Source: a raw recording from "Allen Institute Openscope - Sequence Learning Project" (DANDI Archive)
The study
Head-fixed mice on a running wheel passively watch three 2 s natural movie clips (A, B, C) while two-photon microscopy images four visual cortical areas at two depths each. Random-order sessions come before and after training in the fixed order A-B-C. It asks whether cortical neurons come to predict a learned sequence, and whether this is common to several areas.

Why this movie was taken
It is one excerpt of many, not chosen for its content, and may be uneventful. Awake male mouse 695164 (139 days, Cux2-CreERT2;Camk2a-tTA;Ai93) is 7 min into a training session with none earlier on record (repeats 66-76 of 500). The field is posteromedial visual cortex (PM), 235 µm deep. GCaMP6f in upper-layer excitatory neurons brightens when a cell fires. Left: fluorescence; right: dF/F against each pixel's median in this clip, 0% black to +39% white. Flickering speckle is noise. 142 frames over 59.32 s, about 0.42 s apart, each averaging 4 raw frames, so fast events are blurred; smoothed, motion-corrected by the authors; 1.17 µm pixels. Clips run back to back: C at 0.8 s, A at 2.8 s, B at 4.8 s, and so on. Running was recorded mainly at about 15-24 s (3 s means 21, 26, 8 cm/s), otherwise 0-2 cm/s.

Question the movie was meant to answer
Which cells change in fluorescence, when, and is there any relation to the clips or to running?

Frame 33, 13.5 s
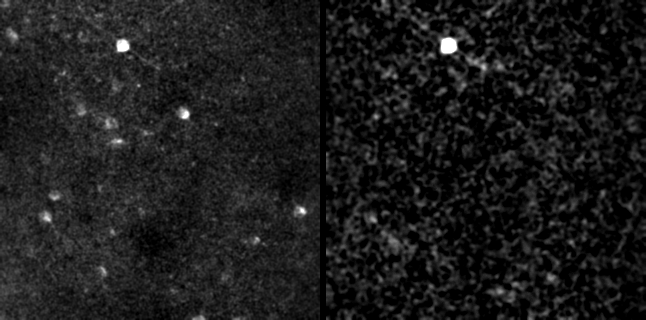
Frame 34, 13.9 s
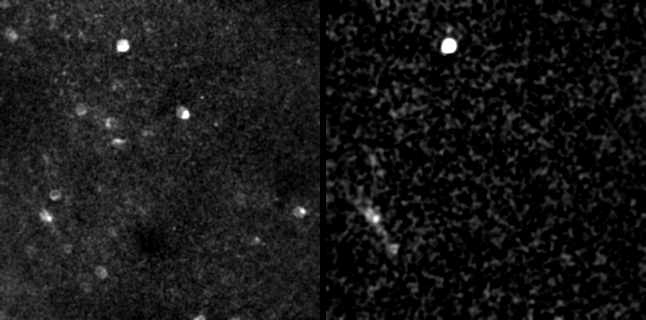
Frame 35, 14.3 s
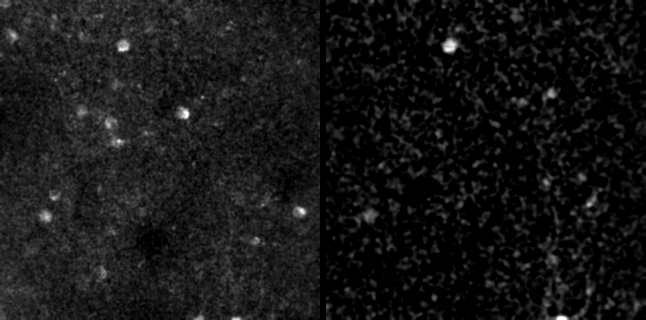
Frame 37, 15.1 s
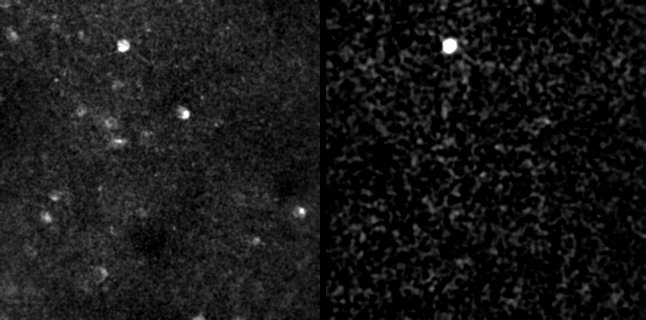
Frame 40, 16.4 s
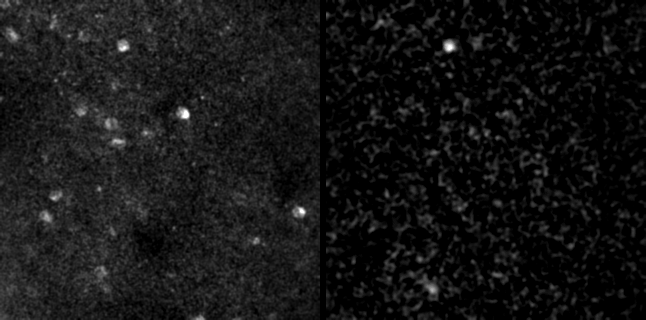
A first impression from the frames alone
This cell may signal the end of any clip rather than late C. The summary treats it as a late-C candidate with exceptions in A. On the 2 s clip cycle the exceptions join the pattern: strong events begin about 1.3-1.8 s into a clip, both in C (14.3, 32.4, 38.3, 50.5, 56.4 s) and in A (10.1, 40.4, 52.6 s). Weak rises near 12.6 and 54.7 s come at the end of B. One weak rise at 15.6 s, 0.8 s into A, breaks the pattern. Elapsed-time coding, anticipation of the next transition, or similar late features in C and A could each explain it (inference). The grouping is post hoc, and the cell is cut by the field edge.

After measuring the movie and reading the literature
Late-clip neuron: mainly clip C, not every ending
One visual-cortex neuron cut by the edge of the picture brightens late in clip C (8 of 10 showings) and sometimes late in clip A, but in a short random-order recording none of 21 B or grey endings drove it, so it more likely follows late content in those clips than signals that any clip is ending.

What could not be settled comes first. The decisive tests, folding whole sessions and comparing with the clip frames, could not be run. The random-order test rests on three events, and its significance depends on the exact window (p 0.015-0.28).

The neuron itself is real. Its soma is cut by the lower edge, but its dendrites brighten with it and alone predict the soma in the held-out half of the clip (r 0.66-0.68). Motion, whole-field brightness and the neighbouring edge neuron do not explain it.

The listed events are there. Late C is the solid part: 8 of 10 C clips show more late than early rise and none the reverse (p 0.005), although dendrites alone give p 0.056. Folding all clips on 2 s gives strong locking (p 0.0001), which made the end-of-clip idea attractive. C supplies most of it: in A the count is 4 clips for and 3 against, in B 3 and 3, and without C no setting gives significant locking (p 0.24-0.36). The list left out early-clip rises at 33.2, 39.1, 45.4 and 35.8 s.

The soma lies outside the same mouse's other fields, but the same dendritic branches appear three and five days later. On day 142, in fixed order, late C repeats (p 0.012), late A is a trend (p 0.18) and B shows no late excess (p 0.75). Yet two B clips have clear events, and strong-event counts do not separate A/C from B (10 of 19 against 2 of 10, p 0.13). On day 144, in random order, three strong events occurred: two at the end of A and one late in C, followed by B, A and grey. None came at the end of 21 B or grey periods (3 of 8 against 0 of 21, p 0.015). One of them falls on an A-to-A change; a strict window leaves 2 of 8 and p 0.069.

So late A may belong with late C, as the first reader suspected, but a signal for the end of any clip is not supported for this cell. The simplest account (inference, about 60%) is an unreliable response to late content in two clips. The nearest opened paper reports several movie-fields in most AM-PM units (PMC10619982), and V1 responses keep their timing while gain varies over weeks (PMC8397750). What remains is one example under shuffled order, not a new kind of response.

Further limits: running in the random-order session, uncorrected p values, 0.42 s frames, dendrite-only signals in later movies, and no clip images to name a feature. No paper for this dataset was found.

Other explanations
1. Elapsed time or end of any clip (about 13%). For: pooled 2 s lock; weak late-B events in the source movie and two clear B events on day 142. Against: no significant lock without C; in random order 0 of 21 equally long B and grey periods ended with a strong event. Caveat: one minute, running animal.
2. Anticipation of a particular next clip or of learned order (about 5%). Against: the three random-order events were followed by B, A and grey; training had only begun in the source movie (repeats 66-76).
3. Late C only, with A and B events spontaneous (about 17%). For: in the source movie A is not different from chance (p 0.39-0.44), and late A on day 142 is not significant. Against: late A on day 144, but on two events.
4. Artefact: motion, screen light, neuropil or neighbour (about 2%). Against: shifts at most 0.3 px, little global correlation, tree-shaped signal, survives neuropil subtraction.
5. Running or arousal (about 3% as the cause of timing). Most strong events fall outside the 15-24 s run; an effect on gain is untested.

Could processing have made it? Averaging 4 frames blurs onsets to about 0.4 s and moves events across window edges, but cannot create a clip preference. The one-minute excerpts can: few repeats leave the A/B comparison underpowered. dF/F display is not the basis; raw fluorescence was used.

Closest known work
Nearest: PMC10619982 (opened in passages): about 97% of AM-PM units are movie-tuned, with about 6 movie-fields per cell; tuning persists in immobile or running mice. Same: a PM cell firing in chosen movie segments. Differs: electrophysiology, one longer movie, no A-B-C training. Left as new: only this cell's example under shuffled clip order.
- PMC8397750 (opened in passages): V1 episodes in repeated clips, precise in time, variable in gain over weeks. Differs: V1, no clip-order test.
- PMC10849505 (opened in passages): after sequence training more V1 cells peak at onset or just before the next transition. Differs: 250 ms gratings, population effect.
- PMC13496207 (opened in passages): pre-stimulus ramps in visual and parietal cortex reflect intrinsic timing, not prediction. Differs: gaps between brief stimuli.
- PMC12094227 (abstract only): ramps between images and through omissions. Differs: task mice.

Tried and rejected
- First script failed on an import.
- A check and the first printed peak times used a 59.32/142 s step, putting late frames up to 0.4 s early; corrected from a check.
- The unmasked day-142 dendrite trace had a 6.7 s peak from the neighbouring edge neuron; those frames were dropped. One A clip is then unmeasured in the late-early test, and counts as no event in the event counts.
- In a check, random-order late-minus-early tests were null (C p 1.0, A p 0.76, n 3 and 5): the A events straddle the window edge, and a tail falls in the next clip. The event counts of a check were chosen after seeing this, hence a check.
- Strict and shifted windows weaken the random-order result (p 0.015-0.28) and the day-142 result (p 0.011-0.68).
- Survey of 60 bright spots for 2 s locking: this cell and one at y 188, x 102 were the two strong hits; most others are noise-level, so no fraction of cells is given.
- Soma in other movies: outside both fields after registration.

